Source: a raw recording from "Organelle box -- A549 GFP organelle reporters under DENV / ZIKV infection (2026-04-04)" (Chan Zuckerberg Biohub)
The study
Live A549 human lung adenocarcinoma cells, each well carrying one GFP-tagged organelle marker, were imaged in 3D every 6 hours on a spinning-disk confocal, either uninfected or infected with Dengue or Zika virus, one well per condition for this marker.

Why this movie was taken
It is one of nine fields of the uninfected control well (D4) for the PEX3 line, to set beside fields of the Dengue (D5) and Zika (D6) wells. Nobody chose it for what it shows. Left panel: GFP-tagged PEX3, a peroxisome marker, as a maximum projection that may not span the whole cell depth, reduced in size, gamma 0.7, fixed contrast; the brightest parts can saturate. Right panel: label-free phase of the same field, one plane. There are 5 frames, at 0, 6, 12, 18 and 24 h after the first; filming began a few hours after virus was added to the infected wells. Scale 0.352 µm per pixel. Cells can move, divide or detach unseen between frames. Bleaching, drift and focus are uncorrected, and fields of one well may overlap. No nuclear or membrane channel is shown.

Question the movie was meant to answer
How do the peroxisome signal and the cells look over 24 h without virus, as a reference for the infected wells?

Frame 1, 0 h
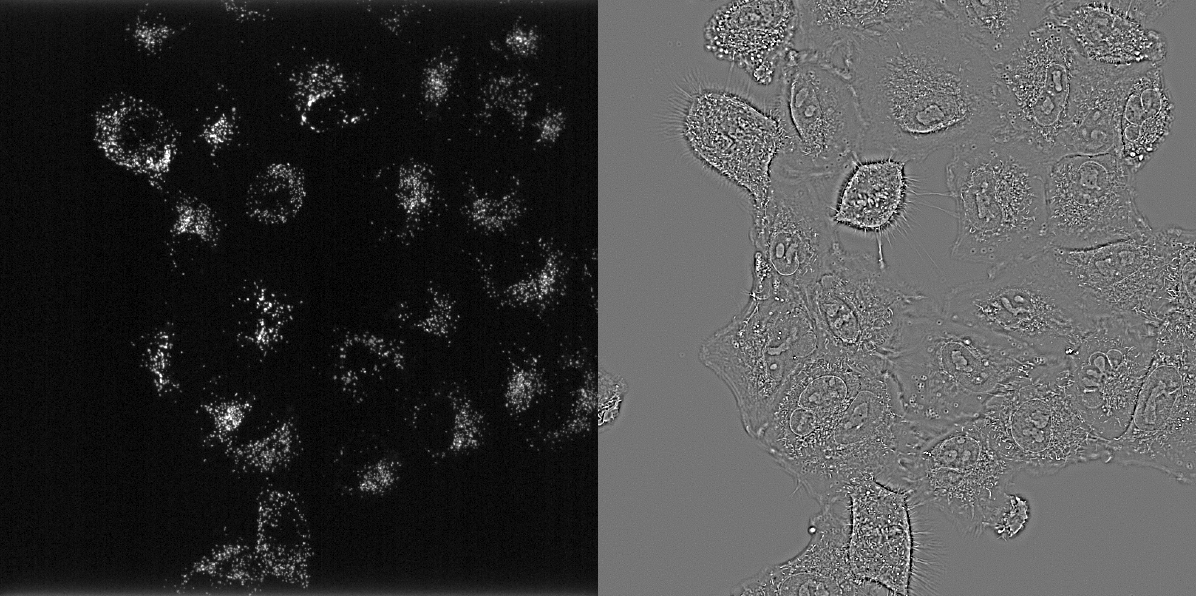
Each of these A549 cells carries a population of peroxisomes, single-membrane organelles that oxidise very-long-chain fatty acids, help make ether lipids and break down hydrogen peroxide. PEX3 sits in their membrane and docks PEX19, which delivers newly made membrane proteins, so GFP-PEX3 marks the organelles themselves. Cells normally maintain their number through growth and fission, new formation and pexophagy, while microtubule motors position them. In other work, peroxisomes also host MAVS antiviral signalling; flavivirus capsid binds PEX19 and lowers peroxisome abundance, though for Zika capsid the loss does not require that binding (PMC8874546). This uninfected well shows how the population behaves without virus.

At the start, the peroxisomes are mostly discrete puncta, with little diffuse PEX3 signal, as expected if the tagged protein is largely in organelle membranes. In flat cells they gather beside or around the nucleus and leave the thin lamellae sparse, probably because the thicker central cytoplasm holds the microtubule organising centre. Three thick cells bristle with fine fibres and show no clear nucleus. In two of them a coarse bar crosses the middle, probably chromosomes lined up at metaphase, with the fibres left by retracting adhesions; the third is less certain. All three keep separate puncta spread through the cytoplasm around a sparser centre. Most other cells form a loose epithelial sheet with clear nuclei and nucleoli, bordering open substrate. Signal differs between cells, from uneven expression, peroxisome number or cell thickness.

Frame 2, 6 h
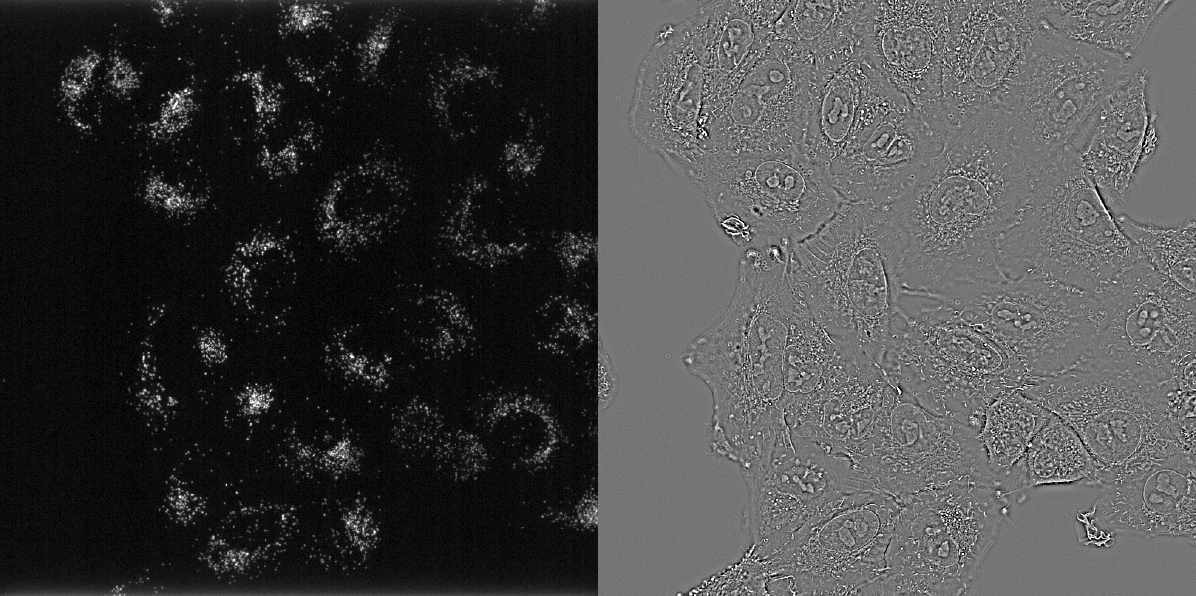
The uninfected cells are finishing divisions and spreading, while their peroxisomes remain discrete puncta without an obvious rise in diffuse PEX3 signal. The three thick, bristling cells seen at 0 h are gone from their places, and flat cells with clear nuclei fill much of the sheet, which covers more of the substrate: bare area falls from about 29% to 20% of the field. That fits mitotic cells dividing and respreading, though migration or loss could contribute, because six hours is too long to match individuals.

In the broad cells, peroxisomes form rings or crescents around the nucleus, often heavier on one side, probably near the microtubule organising centre. Elsewhere they stay in compact clusters, so positioning still varies from cell to cell.

Near the lower free edge, two small, granular cells share a straight border and are probably recent daughters. Each carries a rather dim, evenly scattered set of about 50 detectable puncta, near-equal shares that fit both inheriting peroxisomes, but the division itself was not seen. The sheet shows no widespread rounding or peroxisome loss.

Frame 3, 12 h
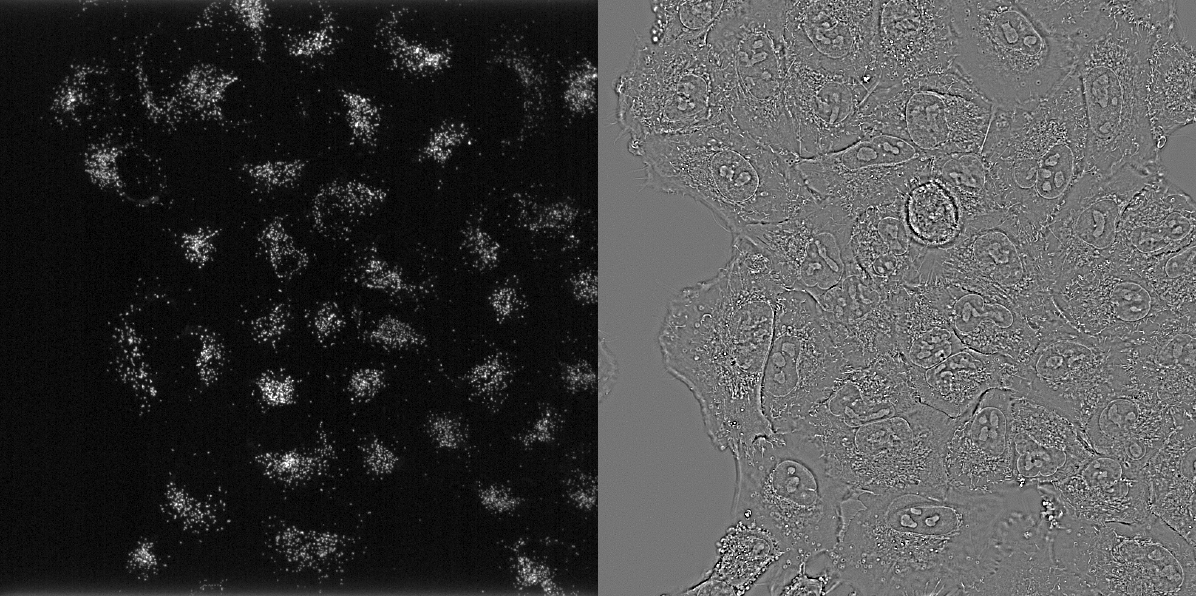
The uninfected sheet is growing denser and spreading: more nuclei are packed into the field, the left margin extends slightly further over open substrate, and flat cells now occupy much of the gap at the lower edge. Division and migration probably both contribute. One cell within the sheet has rounded up with a sharp, thick outline, most likely entering or in mitosis, though phase cannot show chromosomes clearly enough to stage it. Its peroxisomes remain separate puncta around a dimmer interior, so rounding has not dispersed the PEX3 signal.

Where the probable daughters sat at 6 h, flat cells with clear nuclei now lie, consistent with respreading after division.

As cells crowd, most peroxisome populations are compact juxtanuclear clusters, with fewer wide rings; narrower cells probably leave less cytoplasm to spread into. In one edge cell, the cluster sits on the free-edge side of the nucleus, perhaps marking a forward-facing centrosome. Nothing suggests general peroxisome loss.

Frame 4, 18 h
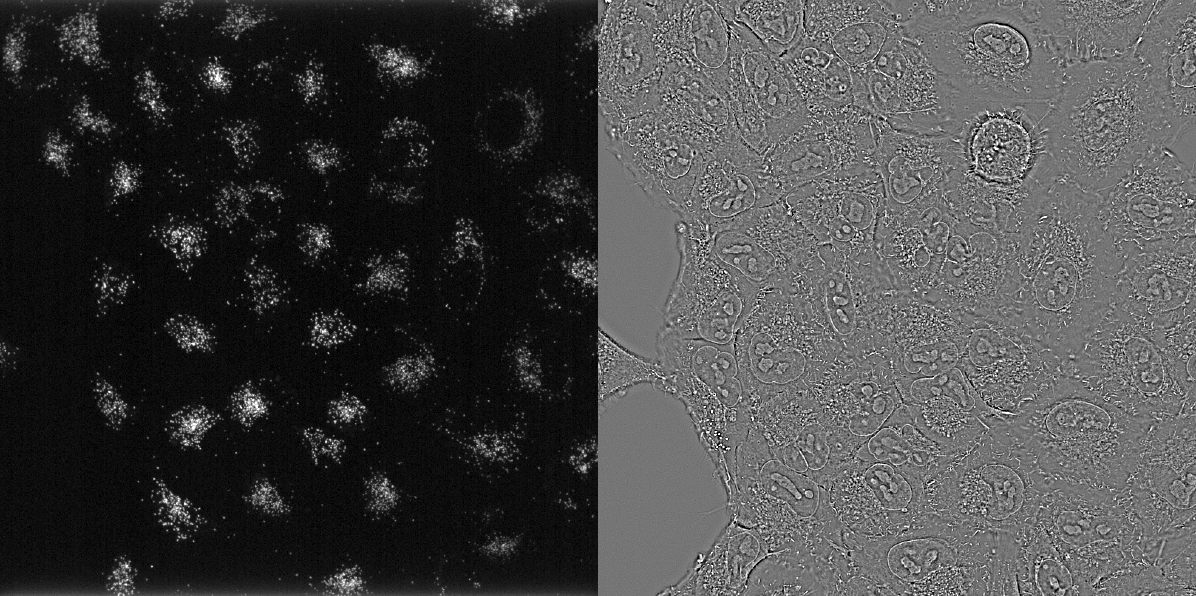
The uninfected sheet keeps filling in, but its free edge has changed character. The broad, bulging lamella on the left margin has given way to smooth, inward-curving borders, while nucleated, granular cells now fill the lower edge, where thin lamella lay at 12 h. A neighbouring cell reaches across open substrate and meets the sheet at one corner, already dividing the open substrate into two bays. Concave edges strung between such attachment points suggest contractile actomyosin tension, though actin is not labelled. Peroxisome clusters in the edge cells beside this contact lie along the edge from their nuclei, not between nucleus and open substrate, so the forward-facing bias suggested at 12 h is not constant.

The cell rounded at 12 h is no longer evident in its place. Nearby, a rounded cell bristles with probable retraction fibres and holds coarse central material that may be condensed chromosomes, most likely another cell in mitosis since six hours would be unusually long for one division. Its peroxisomes remain separate puncta around a dimmer interior.

Elsewhere, compact juxtanuclear clusters dominate, while a few broad cells retain thin perinuclear rings. Peroxisome organisation appears to track cell shape, without general loss or diffuse PEX3.

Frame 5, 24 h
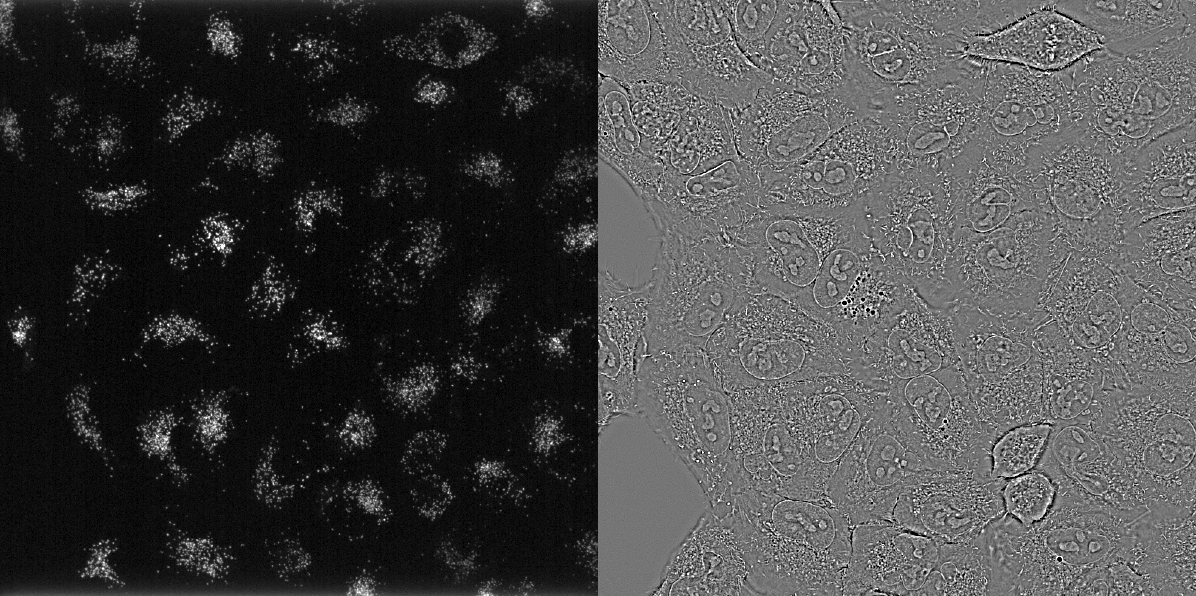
The uninfected cells are still dividing and closing gaps. The neighbour that touched the sheet at one corner at 18 h now has its peroxisome cluster and part of its nucleus in the field and joins the sheet along a broad front, and the two bays on either side have both shrunk.

The bristling round cell is no longer in its place, where flat cells now lie, consistent with completed division. A thick, spindle-shaped cell is in mitosis, probably at metaphase: it has no nuclear outline, and a bar about 13 µm long, probably the aligned chromosomes, crosses its long axis. Its roughly 100 detectable puncta are scattered through the cytoplasm on both sides and almost absent within 5 µm of the plate's centre, as expected if chromosomes and spindle exclude them. They do not form the tight clusters at the spindle poles reported in HEK293 and HeLa cells (PMC2633614). Toward the lower part of the sheet, two small, thick-edged cells touch and are probably new daughters; each holds about 40 scattered puncta, near-equal shares, so both seem to receive peroxisomes.

One cell has filled its juxtanuclear cytoplasm with vesicles that are probably lipid droplets or vacuoles; peroxisomes cluster in the same region, but this view cannot show contact.

Several flat cells now drape peroxisomes as crescents along the nucleus, so crowding does not force every population into a compact cluster; in two edge cells these again lie toward the open substrate. Across 24 h, the PEX3 signal stays punctate without obvious general loss, the baseline for the infected wells.

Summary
A549 cells keep peroxisomes as separate membrane organelles. PEX3 helps insert their membrane proteins, and microtubule motors probably set their position. Here the peroxisomes stayed punctate for 24 h while the cells around them moved and divided.

At 0 h the sheet was loose, with three thick, bristling cells, at least two of them probably in metaphase. By 6 h these were gone and most cells were flat, with rings, crescents or clusters of peroxisomes beside their nuclei, and two small adjoining cells looked like new daughters. At 12 h and 18 h the sheet was denser, compact juxtanuclear clusters dominated, and one rounded, probably mitotic cell at each time kept separate puncta around a dimmer interior. From 18 h the free edge bowed inward where the sheet met a neighbouring cell, and by 24 h the two had joined broadly. A spindle-shaped cell, probably at metaphase, then held scattered peroxisomes excluded from its chromosome plate, another probable daughter pair shared scattered puncta almost equally, and some flat neighbours had crescents. Peroxisome layout thus varied with cell shape and cell-cycle stage, though individual cells could not be followed.

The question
Partly answered. Without virus, peroxisomes remain discrete puncta at all five times, mostly beside or around nuclei, with no obvious general loss or diffuse PEX3 signal: detectable puncta stay at about 44 to 50 per 1,000 µm² of cell layer. The cells stay mostly flat and grow more crowded, as bare substrate falls from about 29% to 4% of the field and distinct peroxisome clusters rise from about 26 to 47. Probable mitotic cells or daughter pairs appear at every time, with no widespread rounding or detachment. The 0 h and 24 h frames show the change in density; 12 h and 18 h show that rounding alone does not disperse PEX3. Infected wells should therefore be compared at matched density, cell shape and cell-cycle stage. Peroxisome number per cell, modest loss or turnover cannot be judged from this reduced, possibly incomplete projection, and one field does not capture the well's variation.

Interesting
1. Probable daughters at 6 h and 24 h carry scattered peroxisomes with roughly half to two thirds of the PEX3 signal of a typical cluster, shared about evenly within each pair (48 and 50 puncta, then 40 and 38). Halving at division would explain much of this, and clusters may be rebuilt as interphase microtubules re-form, though thickness may place organelles outside the projection. I am moderately sure of the pattern and unsure of the cause. Test: image full volumes every few minutes with microtubule and DNA markers, counting peroxisomes per daughter.

2. In the probable metaphase cell at 24 h, peroxisomes are kept out of a zone about 10 µm wide around the chromosomes but are otherwise scattered, without the tight spindle-pole clusters reported in HEK293 and HeLa cells (PMC2633614). A549 cells may rely more on even scattering than on the poles to share peroxisomes; one cell in projection makes this a guess. Test: label DNA and tubulin and follow peroxisomes in 3D through anaphase.

3. One cell at 24 h is packed with vesicles beside its nucleus, with peroxisomes in the same region. These could be lipid droplets feeding fatty acids to peroxisomes, or vacuoles from stress. The vesicles are clear; their identity is a guess. Test: stain neutral lipid and lysosomes, then measure contacts in 3D.

4. The free edge turns from bulging (12 h) to concave (18 h) as the sheet meets a neighbour. Contractile actomyosin may be tensing it; I am fairly unsure, since new attachments alone could shape it. Test: label actin and myosin, cut the edge by laser, and inhibit myosin.

